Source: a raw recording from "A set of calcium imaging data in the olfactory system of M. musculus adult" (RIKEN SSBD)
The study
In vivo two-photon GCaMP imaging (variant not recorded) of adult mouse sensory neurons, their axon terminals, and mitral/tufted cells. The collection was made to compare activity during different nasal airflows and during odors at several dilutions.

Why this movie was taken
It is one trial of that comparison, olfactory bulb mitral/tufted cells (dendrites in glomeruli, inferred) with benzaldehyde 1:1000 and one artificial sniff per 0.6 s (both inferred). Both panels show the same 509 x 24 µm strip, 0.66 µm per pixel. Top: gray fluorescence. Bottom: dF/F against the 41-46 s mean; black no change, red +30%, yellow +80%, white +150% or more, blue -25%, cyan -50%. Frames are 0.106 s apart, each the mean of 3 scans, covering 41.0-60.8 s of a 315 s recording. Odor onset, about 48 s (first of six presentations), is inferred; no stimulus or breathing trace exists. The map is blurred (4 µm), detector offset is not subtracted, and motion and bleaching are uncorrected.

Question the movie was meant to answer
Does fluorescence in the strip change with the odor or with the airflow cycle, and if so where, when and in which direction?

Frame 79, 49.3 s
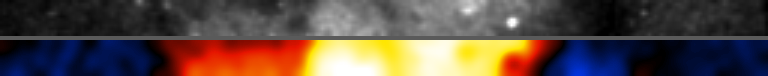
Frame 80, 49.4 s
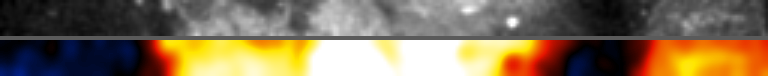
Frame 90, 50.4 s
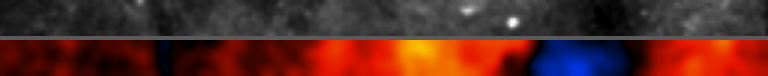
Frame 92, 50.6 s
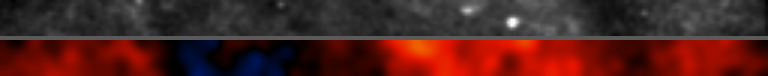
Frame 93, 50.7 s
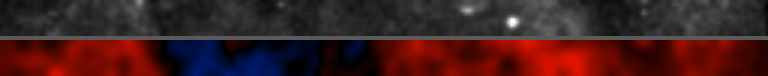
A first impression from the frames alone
Depth of suppression does not follow strength of excitation. Frames: the core and late territory reach or pass 150% above their means, while the third patch is no stronger. Yet the third patch falls deepest, about 15% low and over 20% at its center, and recovers over some 9 s. The core dips only about 10%, and the late territory does not undershoot. Inside the third patch, the lower side is both more strongly excited at 49.3 s and more deeply suppressed later. Inference: a generic aftereffect that scales with spikes, indicator buffering or bleaching would not give this order. Differences in inhibition, sensory adaptation or tonic drive before the odor could. In raw fluorescence the third patch stands out mildly before odor and less so afterwards, which fits loss of a tonic component. The map saturates near 150%, so peak ranking is limited.

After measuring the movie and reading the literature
After-odor dimming does not track response strength
In one strip of one mouse's olfactory bulb, the least excited of four odor-responding patches fell lowest and longest after the odor, in both recordings examined, probably because it was more active before the odor, though the cause was not tested.

What is not tested comes first: the cause. No input or inhibitory signal, odor-free trial or later presentation was available, and everything comes from one field in one animal.

Several neighbouring territories of this olfactory bulb strip light up at about 49.3 s, and some then fall below their pre-odor level. The first reader claimed that the depth of the fall does not follow the strength of the excitation. In both recordings examined, the third patch has the weakest response of four territories and the deepest mean dip: -0.047 and -0.0445 display units, against -0.029 and -0.023 in core1. The late territory has the highest peak and no dip, in both. Counted over the six territory pairs, stronger goes with deeper once by peak but three times by integral, so the fair statement is absence of an ordering by integrated response. Absolute changes do not depend on the unknown detector offset, and the order of means survives every offset tried, although third and core1 overlap at the higher ones.

Some measurements pull the other way. Over the whole strip, silent tissue included, and inside each patch, stronger response does go with deeper dip. Core2 falls briefly about as far as the third patch once offset is removed. Slow recovery is shared by core1, with wide errors, and the third patch has not recovered when the movie ends.

The most useful extra result is that within the third patch and core together the dip follows pre-odor brightness (r -0.90 and -0.91) and not mean response (+0.19 and +0.39). During the dip these patches converge towards similar levels. This fits the reader's idea of a lost tonic component: a patch that stands higher can fall further. It is also a rather ordinary floor effect, and brightness may partly reflect indicator amount. It does not explain the late territory, which is nearly as bright and never dips. Residual excitation could hide its dip in the main recording (+34 to +40% for about 2 s), but less easily in the other. The third patch's dip needs no sniff pulses, since it is as large under continuous airflow. The interpretation is partly supported.

Averaging, blur, movement and the baseline excerpt are unlikely sources: the dip lasts seconds, a bright bead stays within 0.7 px, a small bright spot keeps its contrast, and the third patch's lowest pre-odor level exceeds its highest level at 51.6-55 s in both recordings.

The nearest paper opened, PMC4801895, finds post-stimulus suppression that scales with activity within 100 ms and itself names a floor effect. PMC8059884 attributes most glomerular suppression to reduced drive. What remains new is a seconds-long example that follows baseline and not integrated response, in two recordings. The source paper could not be read.

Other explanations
1. One aftereffect scaling with integrated response (buffering, common AHP, bleaching). Against: third patch weakest and deepest, 2 of 2 recordings; late territory has the highest peak and no dip, 2 of 2; signal recovers. For: whole-strip and within-patch correlations (see observation), and 3 of 6 pairs by integral. About 10% as sole cause; a contribution within each patch is not excluded.
2. Patch-specific inhibition, adaptation or intrinsic current, beyond a floor effect. For: late territory exception, core2 fast against core1 slow, and a fractional dip still larger in the third patch. About 25%; not separable here.
3. Residual excitation masks dips in the late territory. For: in main it stays +34 to +40% for about 2 s after the response, then +10 to +16%. Against: in the other recording it stays within -4% to +10% throughout, so cancellation would have to be close. About 15% as an important contributor.
4. Offset or denominator. Does not make the order (absolute change agrees) but sets the percentages and the third-core1 gap. <5%.
5. Unusual baseline excerpt. The third patch is steady in main (0.118, 0.117, 0.120 in successive thirds) and less so in the other (0.111, 0.127, 0.121), and its lowest 0.64 s before odor (0.108, 0.106) exceeds its highest during 51.6-55 s (0.076, 0.081) in both. <5%.
6. Movement or focus: bead stable, spot contrast kept, repeat. <5%. Blood absorption: no second color to test it; sharp patch borders make it unlikely, about 5%.
(Some of these can act together.)

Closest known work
NEAREST: PMC4801895 (opened): light-driven mitral/tufted cells reduce firing after the stimulus; the reduction correlates with activity during stimulation (r=0.76), and a floor effect (cells with low baseline can only fall a little) is named as an alternative. Same: suppression after excitation, and the floor idea. Differs: 8-100 ms, firing of single cells, light not odor, and scaling with activity. Left as new: seconds-long dips in neighbouring patches that follow pre-odor brightness and not integrated odor response, in one field.
PMC8059884 (opened): mitral/tufted glomerular calcium follows glutamate input; biphasic glutamate responses 3.5% of 748 pairs; suppression mostly read as less drive. Passages read do not rank dip against excitation.
PMC4219419 (opened): heterogeneous slow mitral dynamics, occasional off-responses.
PMC4585128 (opened): 30 s odor lowers later odor responses for minutes through peripheral adaptation; not lost baseline.
PMC11908152 (opened): more excitation goes with more suppression across concentrations, in different glomeruli.
PMC3610170, PMC4863144 (opened): nothing on this in passages read.
PMC6597857, PMC8578712, PMC4254087, PMC4672005: search listing only.

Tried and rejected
- My first draft said that pre-odor brightness does not predict the dip. Leaving out the late territory, it predicts it well (r -0.90, -0.91); corrected.
- My first draft said that slow fluctuations shrink in the dip. Matched windows make this weak.
- Ranking as an offset artefact: order of means survives.
- Loss of sniff-pulse drive as cause of the third patch's dip: little change, and dip present without pulses.
- Movement or focus: not seen.
- Upper/lower gradient inside the third patch as mechanism evidence: brightness has the same gradient.
- Vessel percentages after vessel-based offset: meaningless, not used.
- Could not be run: other five presentations, true detector offset, odor-free trial, glutamate or axon imaging.
- Data handling: averaging of 3 scans could not make a dip lasting seconds; the 4 um blur mixes neighbours only near borders; the 20 s excerpt cuts off full recovery and hides later presentations.

